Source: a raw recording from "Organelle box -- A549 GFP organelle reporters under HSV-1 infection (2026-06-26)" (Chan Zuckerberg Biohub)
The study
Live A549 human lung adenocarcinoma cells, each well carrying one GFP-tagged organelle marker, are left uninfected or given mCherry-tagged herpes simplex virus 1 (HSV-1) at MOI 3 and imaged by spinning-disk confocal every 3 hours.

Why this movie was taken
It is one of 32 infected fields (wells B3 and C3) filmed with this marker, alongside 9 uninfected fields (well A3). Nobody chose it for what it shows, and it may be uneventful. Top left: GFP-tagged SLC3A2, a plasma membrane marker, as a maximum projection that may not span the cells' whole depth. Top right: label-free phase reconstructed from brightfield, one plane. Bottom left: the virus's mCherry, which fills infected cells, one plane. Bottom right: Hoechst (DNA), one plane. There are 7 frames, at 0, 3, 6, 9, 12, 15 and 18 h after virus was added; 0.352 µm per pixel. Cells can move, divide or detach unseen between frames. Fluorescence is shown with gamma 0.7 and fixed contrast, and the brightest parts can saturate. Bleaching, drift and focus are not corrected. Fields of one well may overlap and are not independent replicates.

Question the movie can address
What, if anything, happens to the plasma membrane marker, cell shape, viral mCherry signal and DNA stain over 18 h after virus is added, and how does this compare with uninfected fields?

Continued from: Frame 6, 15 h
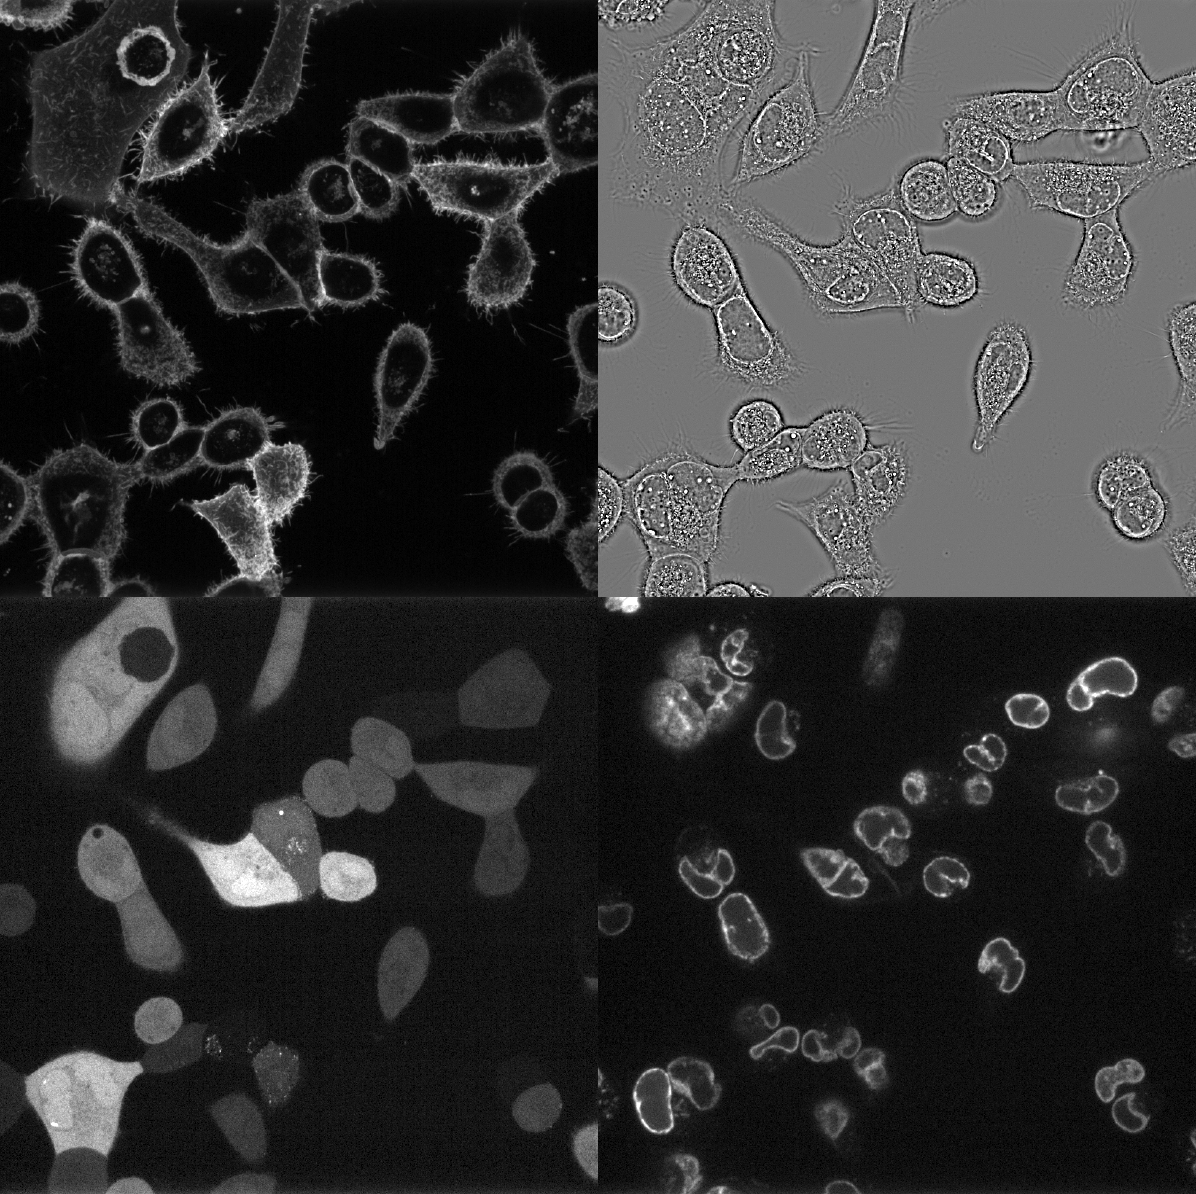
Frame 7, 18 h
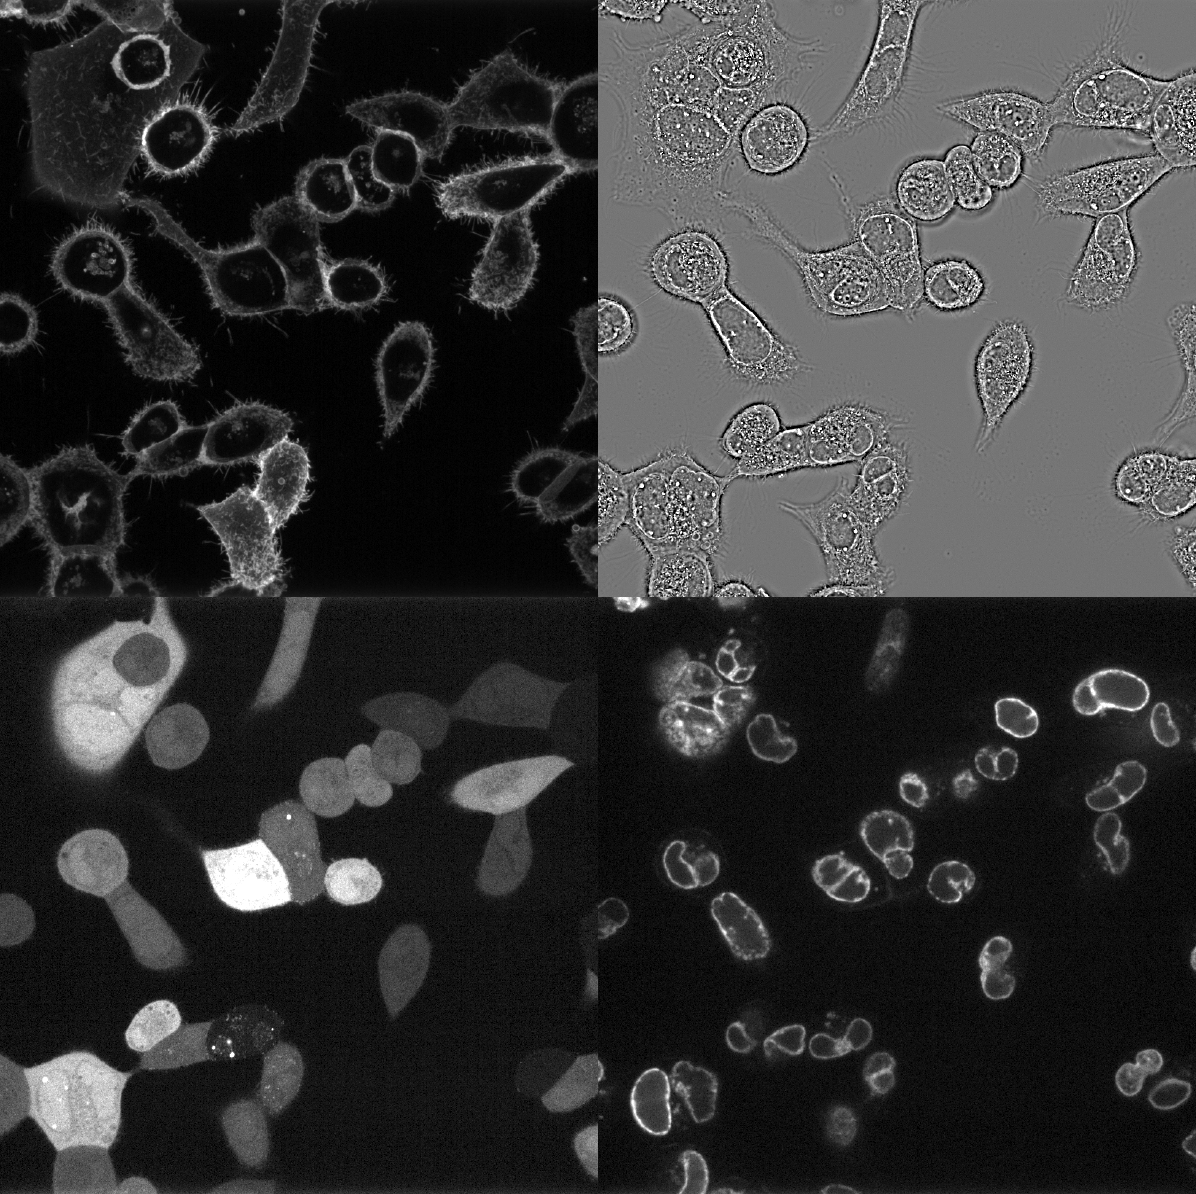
Infection is still deepening cell by cell at 18 h, without visible lysis. The brightest central cell now saturates and has drawn most of its cytoplasm out of its tail, leaving a thin SLC3A2-positive process. The small round cell at the lower left and the elongated cell at the right more than doubled in mCherry, while the lone teardrop cell and the lower cell of the left pair barely changed, probably because viral expression has plateaued there.

The round cell within the large infected cell's outline is now clearly mCherry-positive. It remains dimmer behind an intact SLC3A2 ring, which favours its own infection over fusion. Its Hoechst already showed voids at 15 h, when its mCherry was barely above background, so chromatin displacement can precede clear reporter signal.

The spindle cell beside it has rounded, so shape remains dynamic. SLC3A2 clumps are more prominent, including vesicle-like rings in the left pair's upper cell, probably swollen endosomes or Golgi. Surface signal is weaker: the bright pair, spread again as at 3 h, has lost about a third of its SLC3A2 brightness.

Two uninfected fields at 18 h are nearly confluent, with no mCherry and no chromatin voids, and mitotic cells in one of them. Infected SLC3A2-bearing cells cover only about 37% of this field, so the retraction and nuclear change are unlikely to be culture stress alone.

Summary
HSV-1 is reprogramming A549 cells whose SLC3A2-marked membrane stays continuous but dims. At 0 h the cells are spread and mCherry-negative. Some retract by 3 h, and by 6 h many have lost contacts and hang on retraction fibres, although only about three are faintly positive, one of them the first cell seen to bleb and round. Around a dozen express mCherry by 9 h, most brighten by 12 h, and nearly all are positive by 15–18 h, at very unequal levels. Nuclei change in parallel: evenly stained DNA gives way to thin rims around voids, first clear at 6 h and widespread by 15 h. Replication compartments pushing chromatin outward, known from other HSV-1 work (PMC6832731), are the likeliest cause, but no viral DNA or protein marker confirms this. Some infected cells probably fuse: two central cells with separate outlines at 6 h share one cytoplasm with two nuclei from 9 h. Internal SLC3A2 clumps become more prominent from 9 h, probably in Golgi or endosomes. Rounding is partly reversible, since several positive cells re-spread or elongate. I see no lysis by 18 h, though unseen detachment is possible.

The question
Largely answered, from this field, two other infected fields and two uninfected fields. Mean SLC3A2 signal per field falls to about a third of its 0 h level here (35–39% in the other infected fields) but rises about 1.5–1.9-fold in uninfected ones. Much of the fall is lost cell cover (74% to 37%, against 58–63% rising to 95–97% uninfected). Signal within the outlines also falls by about 40%, with no consistent fall in uninfected cells, so bleaching is an unlikely cause. Part may still be membrane of taller cells lying outside the imaged depth; the bright pair, spread at both 3 and 18 h, nevertheless dims by about a third. Cells retract and round early (3–9 h), then some re-spread (12–15 h), while uninfected cells stay flat and keep increasing in number. Viral mCherry is faint at 6 h, accelerates by 12 h and is nearly universal but uneven by 18 h; uninfected fields show none. Hoechst moves from even staining (0 h, slightly out of focus) to rims around voids (6–18 h), a change absent in uninfected fields. Well differences cannot be excluded, since all uninfected fields come from one well.

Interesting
1. Retraction and some chromatin voids precede detectable mCherry. One spotted cell has voided chromatin at 15–18 h with little diffuse reporter. This could mean delayed or weak reporter expression. Ordering is moderately certain, and the absence of both changes in uninfected fields supports a viral cause. Test: ICP4 and ICP8 staining, UV-inactivated virus, and a replication inhibitor.

2. SLC3A2 accumulates inside infected cells, including ring-like structures at 18 h, while surface signal falls. Blocked recycling, Golgi disruption or entry with viral glycoproteins could explain it. I see no comparable clumps in uninfected cells, but their flat upper surface could hide them, so the accumulation is likely rather than certain, and its compartment is unknown. Test: full-depth stacks, co-staining of Golgi, endosomes and gB, and following surface-labelled SLC3A2.

3. Two cells in the small round cluster, probably the narrow pair from 0 h, have smooth oval nuclei at 9 h but small, irregular ones at 15–18 h, with at most a narrow void, unlike neighbours with broad rims. Their mCherry keeps rising through 18 h, so they still hold reporter and have not lysed. Recent division might alter infection, or a single plane may cut only the nuclear cap; early death is less likely but possible. Confidence is low. Test: nuclear z-stacks, tracking from mitosis, and a caspase reporter.

